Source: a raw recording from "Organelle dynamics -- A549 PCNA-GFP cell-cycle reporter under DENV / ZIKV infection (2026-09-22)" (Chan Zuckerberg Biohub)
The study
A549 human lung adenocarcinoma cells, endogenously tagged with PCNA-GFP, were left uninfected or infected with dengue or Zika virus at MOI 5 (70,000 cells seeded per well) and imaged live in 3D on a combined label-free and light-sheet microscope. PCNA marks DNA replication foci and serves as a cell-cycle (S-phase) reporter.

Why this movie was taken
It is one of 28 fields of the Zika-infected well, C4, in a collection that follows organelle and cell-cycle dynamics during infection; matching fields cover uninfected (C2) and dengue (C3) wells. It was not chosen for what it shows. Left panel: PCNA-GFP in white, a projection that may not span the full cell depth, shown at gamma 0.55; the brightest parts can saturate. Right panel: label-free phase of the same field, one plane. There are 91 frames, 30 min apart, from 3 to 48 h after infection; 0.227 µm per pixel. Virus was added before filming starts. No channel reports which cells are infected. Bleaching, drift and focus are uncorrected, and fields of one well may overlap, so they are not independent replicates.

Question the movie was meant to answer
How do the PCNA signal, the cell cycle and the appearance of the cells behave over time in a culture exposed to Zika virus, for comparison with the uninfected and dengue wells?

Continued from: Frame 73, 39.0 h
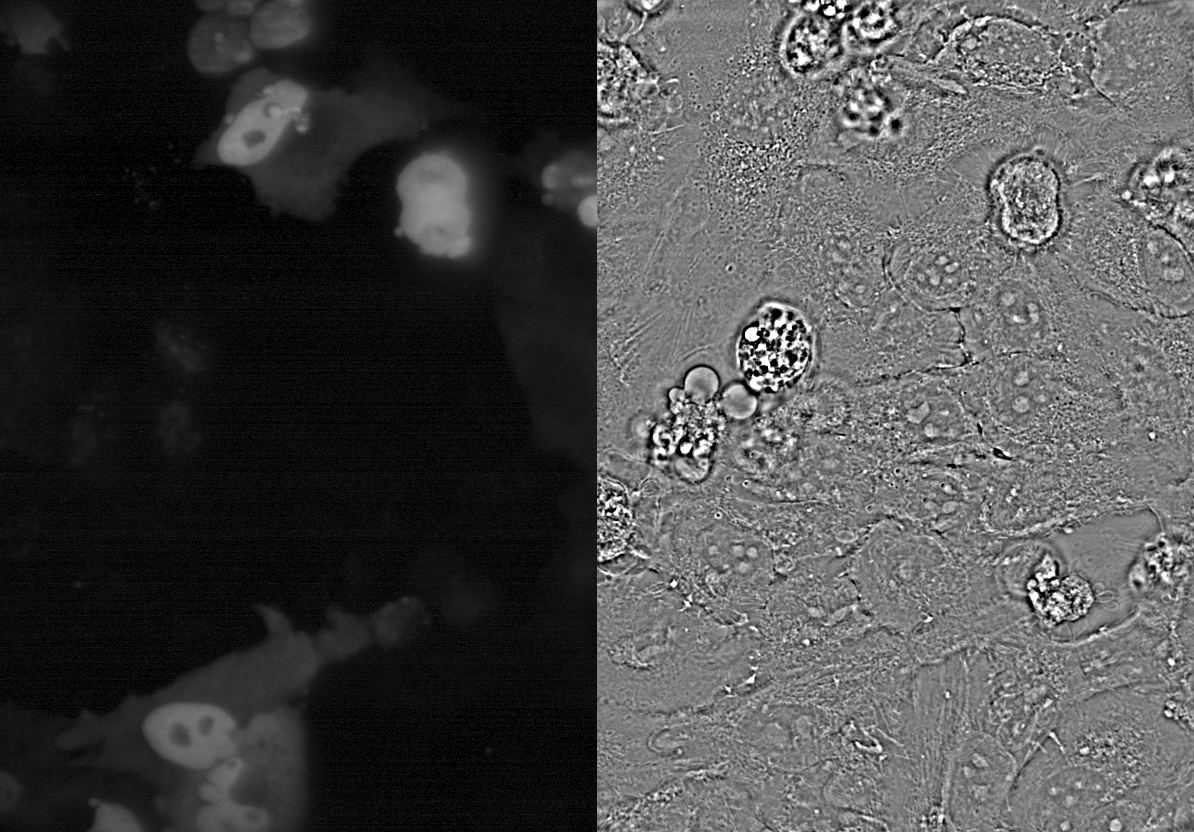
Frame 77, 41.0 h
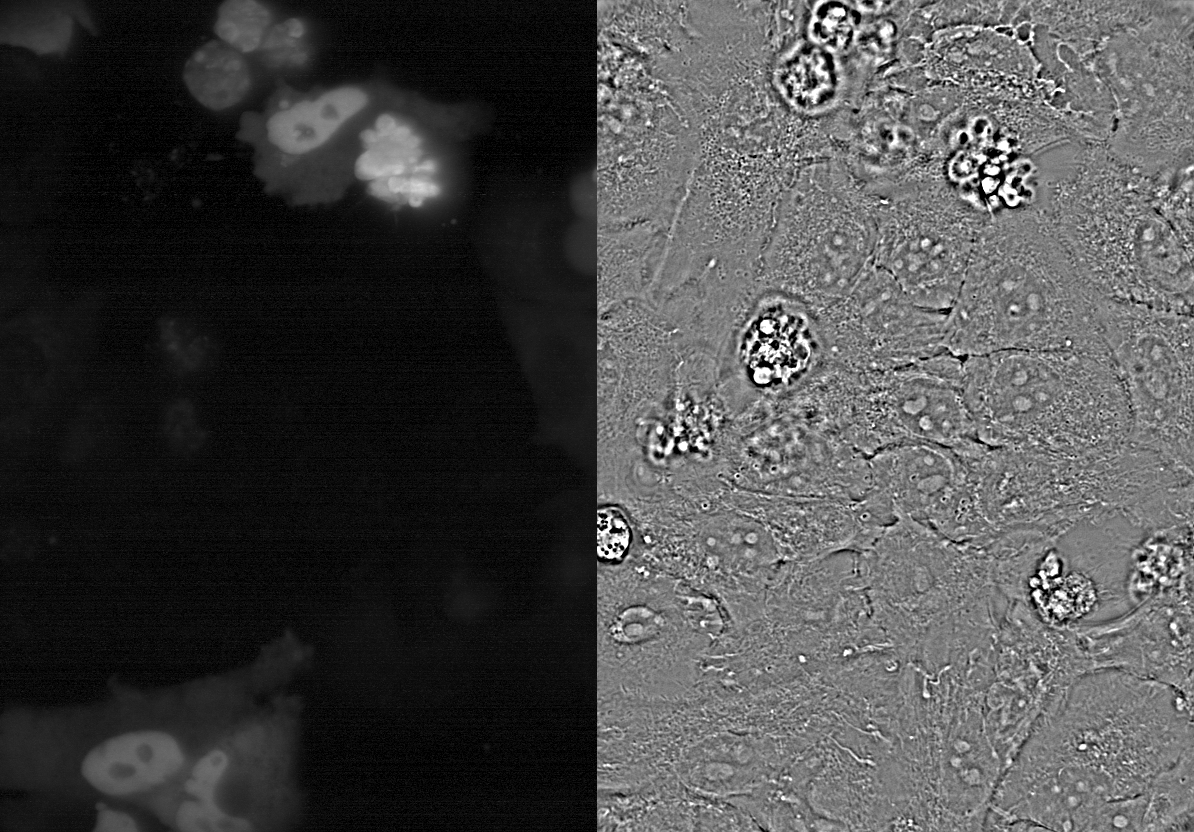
The right-hand cell completes its separation, but its two daughters probably then begin to die. At 39.5 h the dividing cell erupts in blebs along its whole length, and by 40 h it has become two distinct PCNA-containing bodies, confirming the anaphase or telophase reading. Brief blebbing is normal while cortical tension is redistributed at mitotic exit, and earlier daughters here flattened within about an hour. These two instead stay knobbly and refractile and draw back together by 41 h, with no visible nuclei or spread margins. That suggests apoptosis soon after division, although delayed respreading remains possible. Virus, a faulty mitosis or imaging stress could each be responsible.

Left of the centre, the dying PCNA-poor cell's large clear blebs fade from 39.5 h and are gone by 41 h, as expected when membranes rupture and contents leak out (secondary necrosis).

The PCNA-positive cell beside the daughters stays spread, with an intact, smooth nucleus; the small PCNA-containing spheres around it may be debris. No readable nucleus shows S-phase foci now.

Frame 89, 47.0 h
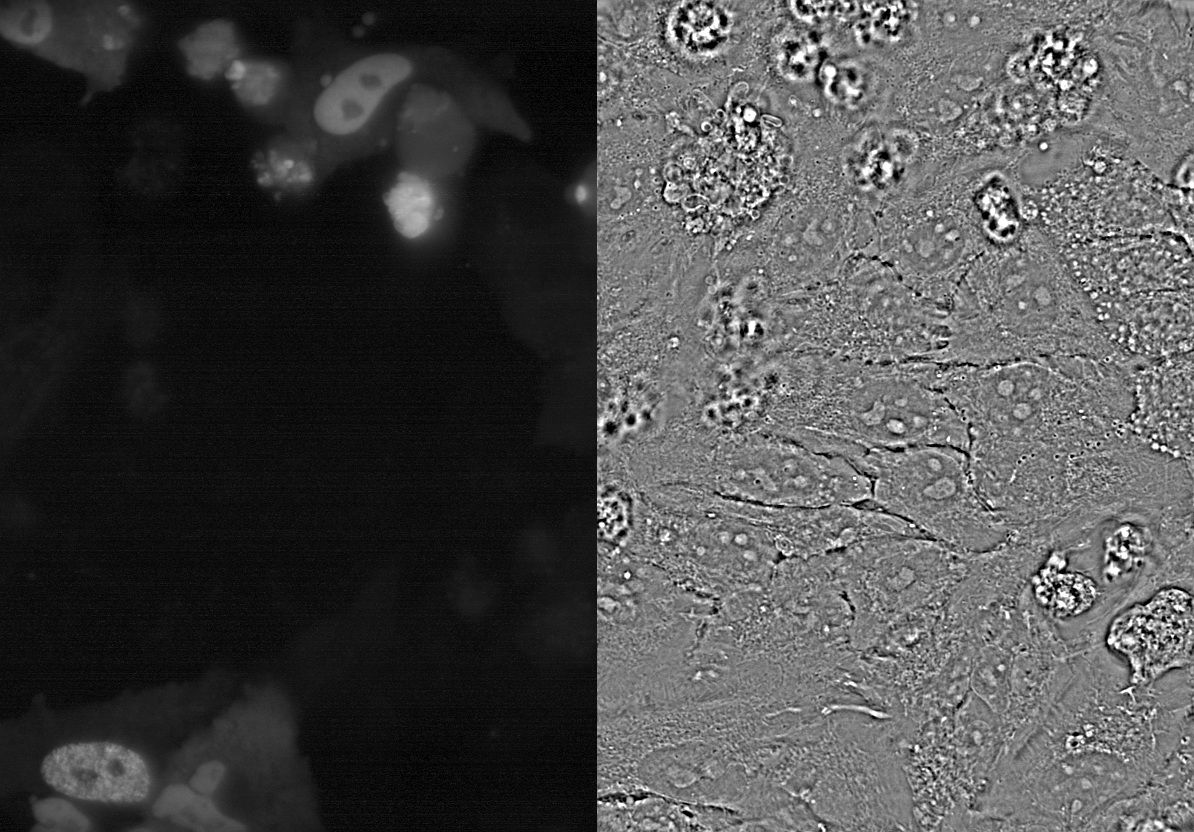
New DNA replication begins and cells still divide here, even as cell loss spreads. The lower-left PCNA-positive nucleus, nearly smooth at 42 h, fills with foci by 42.5 h and keeps them, finer and more crowded, at 47 h. Sustained foci that spare the nucleoli fit early S; damage recruitment is less likely. Late exposure to virus has therefore not stopped S-phase entry in this cell, whose infection status is unknown.

At the right edge, two cells with faint PCNA round up on retraction fibres at 45.5 h. By 46 h one has become two touching spheres and the other two flat, granular cells; by 46.5 h four cells are spread where two rounded. Both therefore divided, and the spheres along the new cells' margins fit the blebbing of recent mitotic exit. A PCNA-poor cell below them also rounds at 45 h and respreads, probably after mitosis.

The two right-hand daughters fare badly. One stays compact, blebbed and bright. The other loses most of its PCNA signal by 45.5 h and becomes a swollen, dim body, suggesting membrane rupture and leakage of soluble PCNA. PCNA-poor cells at the upper left and at the right edge blebbed by 44.5–45 h and remain vesicular at 47 h, so they are probably dying, and the central vacuole-filled sphere collapses by 44 h. Central cells keep intact nuclei and nucleoli, so the damage remains patchy.

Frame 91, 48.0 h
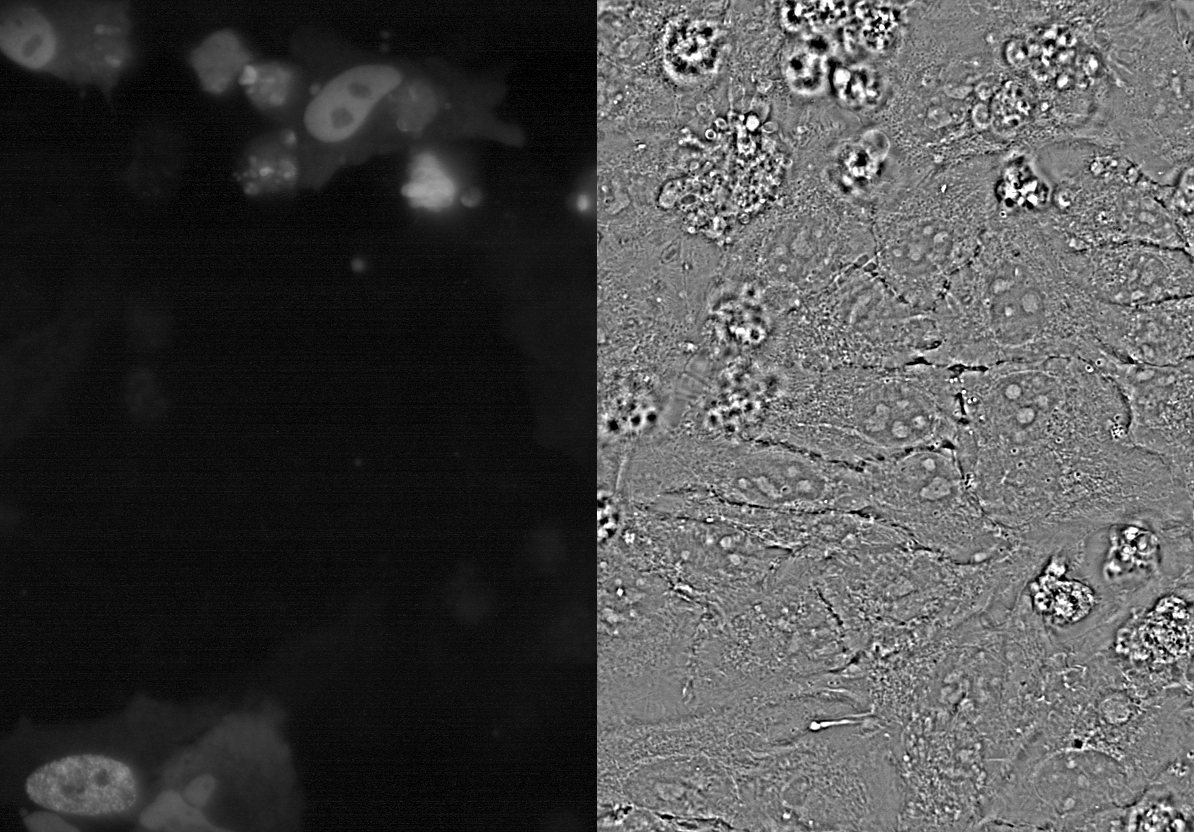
The lower-left cell is still in early S phase at the end of the movie: about 5.5 h after its PCNA foci appeared, they remain fine and crowded around clear nucleoli. The PCNA-positive nucleus beside the dying daughters also stays intact and smooth.

The four new cells at the right edge complete mitotic exit. Their marginal blebs thin out, nuclei with nucleoli become visible by 47.5–48 h, and they join the sheet side by side, so normal-looking divisions still succeed at 46–48 h after exposure.

The dimmer of the two dying daughters has probably ruptured. Its swollen body fades further by 47.5 h and is mostly gone by 48 h, leaving a small PCNA-containing remnant. This makes respreading unlikely and fits secondary necrosis. Its sister stays bright and blebbed, with a small PCNA-containing sphere now beside it. The contracted PCNA-poor cell at the lower right puts out a clear bleb at 47.5 h and becomes a vesicular mass, strengthening the case for death.

Replication, division and accumulating death thus coexist here. Three uninfected fields at the same age keep nearly intact sheets, so the deaths are unlikely to be turnover or imaging stress alone, but which cells are infected remains unknown.

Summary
PCNA clamps gather at replication forks in S phase and are released when copying ends, so their pattern tracks the cell cycle in these A549 cells. The sheet first crawls into its gaps (3–9.5 h), while a top cell passes through mitosis at 4–5.5 h. The lower-left cell moves from early or mid S to late S, loses its foci by 8 h and enters mitosis at 11.5 h, with no second daughter seen. The upper-left cell replicates from about 8 to 20 h and has divided by 23–24 h. A right-hand cell starts S phase near 23 h, loses its clusters by 37.5 h and divides at 39–40 h. PCNA-poor cells, which the reporter cannot stage, also round, divide and respread repeatedly (15–16, 18.5–22, 33.5–35 and 45.5–46.5 h).

Cell loss builds from about 28 h. PCNA-positive cells break into bright bodies, most abruptly at 34.5 h, and PCNA-poor cells contract, bleb and sometimes appear to rupture. The late daughters probably die too. Yet a lower-left cell enters S phase by 42.5 h and is still replicating at 48 h, and many central cells keep intact nuclei.

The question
Largely answered for the culture, not for infected cells. PCNA runs through ordered S-phase patterns (3–8, 8–20 and 23–37.5 h), division continues to 46 h and S-phase entry to 42.5 h, so there is no well-wide cycle arrest. Appearance changes from a spreading sheet at 8.5 h to one with scattered dying cells at 35 and 48 h. Three uninfected fields imaged the same way become dense, nearly intact sheets by 48 h with very few dying cells, whereas a second Zika field and a dengue field also fill with blebbed bodies. The deaths are therefore associated with virus exposure and are unlikely to be imaging stress or turnover alone. Their timing fits reports that A549 cells undergo apoptosis by 48 h at high Zika doses (cited in PMC7349056). One well per condition, few readable nuclei and no infection marker leave open whether infected cells cycle or die differently.

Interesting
1. Death follows time since exposure more than time since mitosis. Cells that passed mitosis at about 4, 12 and 23 h are all lost between 28 and 34 h, that is about 24, 17 and 7–11 h after mitosis. Daughters in the uninfected fields respread and survived, and one pair began S phase about 7 h after dividing. The right-hand daughters, which bleb within an hour of dividing at 39–40 h, could add a mitotic hazard; Zika causes mitotic abnormalities in neural progenitors (PMC5180086). Confidence is moderate for the timing, low for mitosis (few cells). Test: track sister fates across wells with a caspase reporter and viral-antigen staining afterwards.

2. Nuclear PCNA returns at very different speeds after mitosis, and slow return is not specific to Zika. In the lower-left daughter the nuclear-to-cytoplasmic ratio rises from about 1 to 4 in 7 h; one uninfected daughter takes 8.5 h to go from about 1 to 3, while others exceed 2.5 within 0.5 h. The top cell stays near 1 for about 20 h. The dim upper-left daughters do import PCNA but hold little of it. Cells with much cytoplasmic PCNA may differ in tagged-protein level or import. Test: co-image an NLS reporter and lamin in control and infected cells.

3. The upper-right nucleus becomes lobed and tapered by 22 h, about 12 h before its cell fragments. Virus-remodelled ER or squeezing by neighbours could deform it. Confidence in a link to death is low. Test: label ER and viral RNA, then ask whether nuclear shape predicts death.

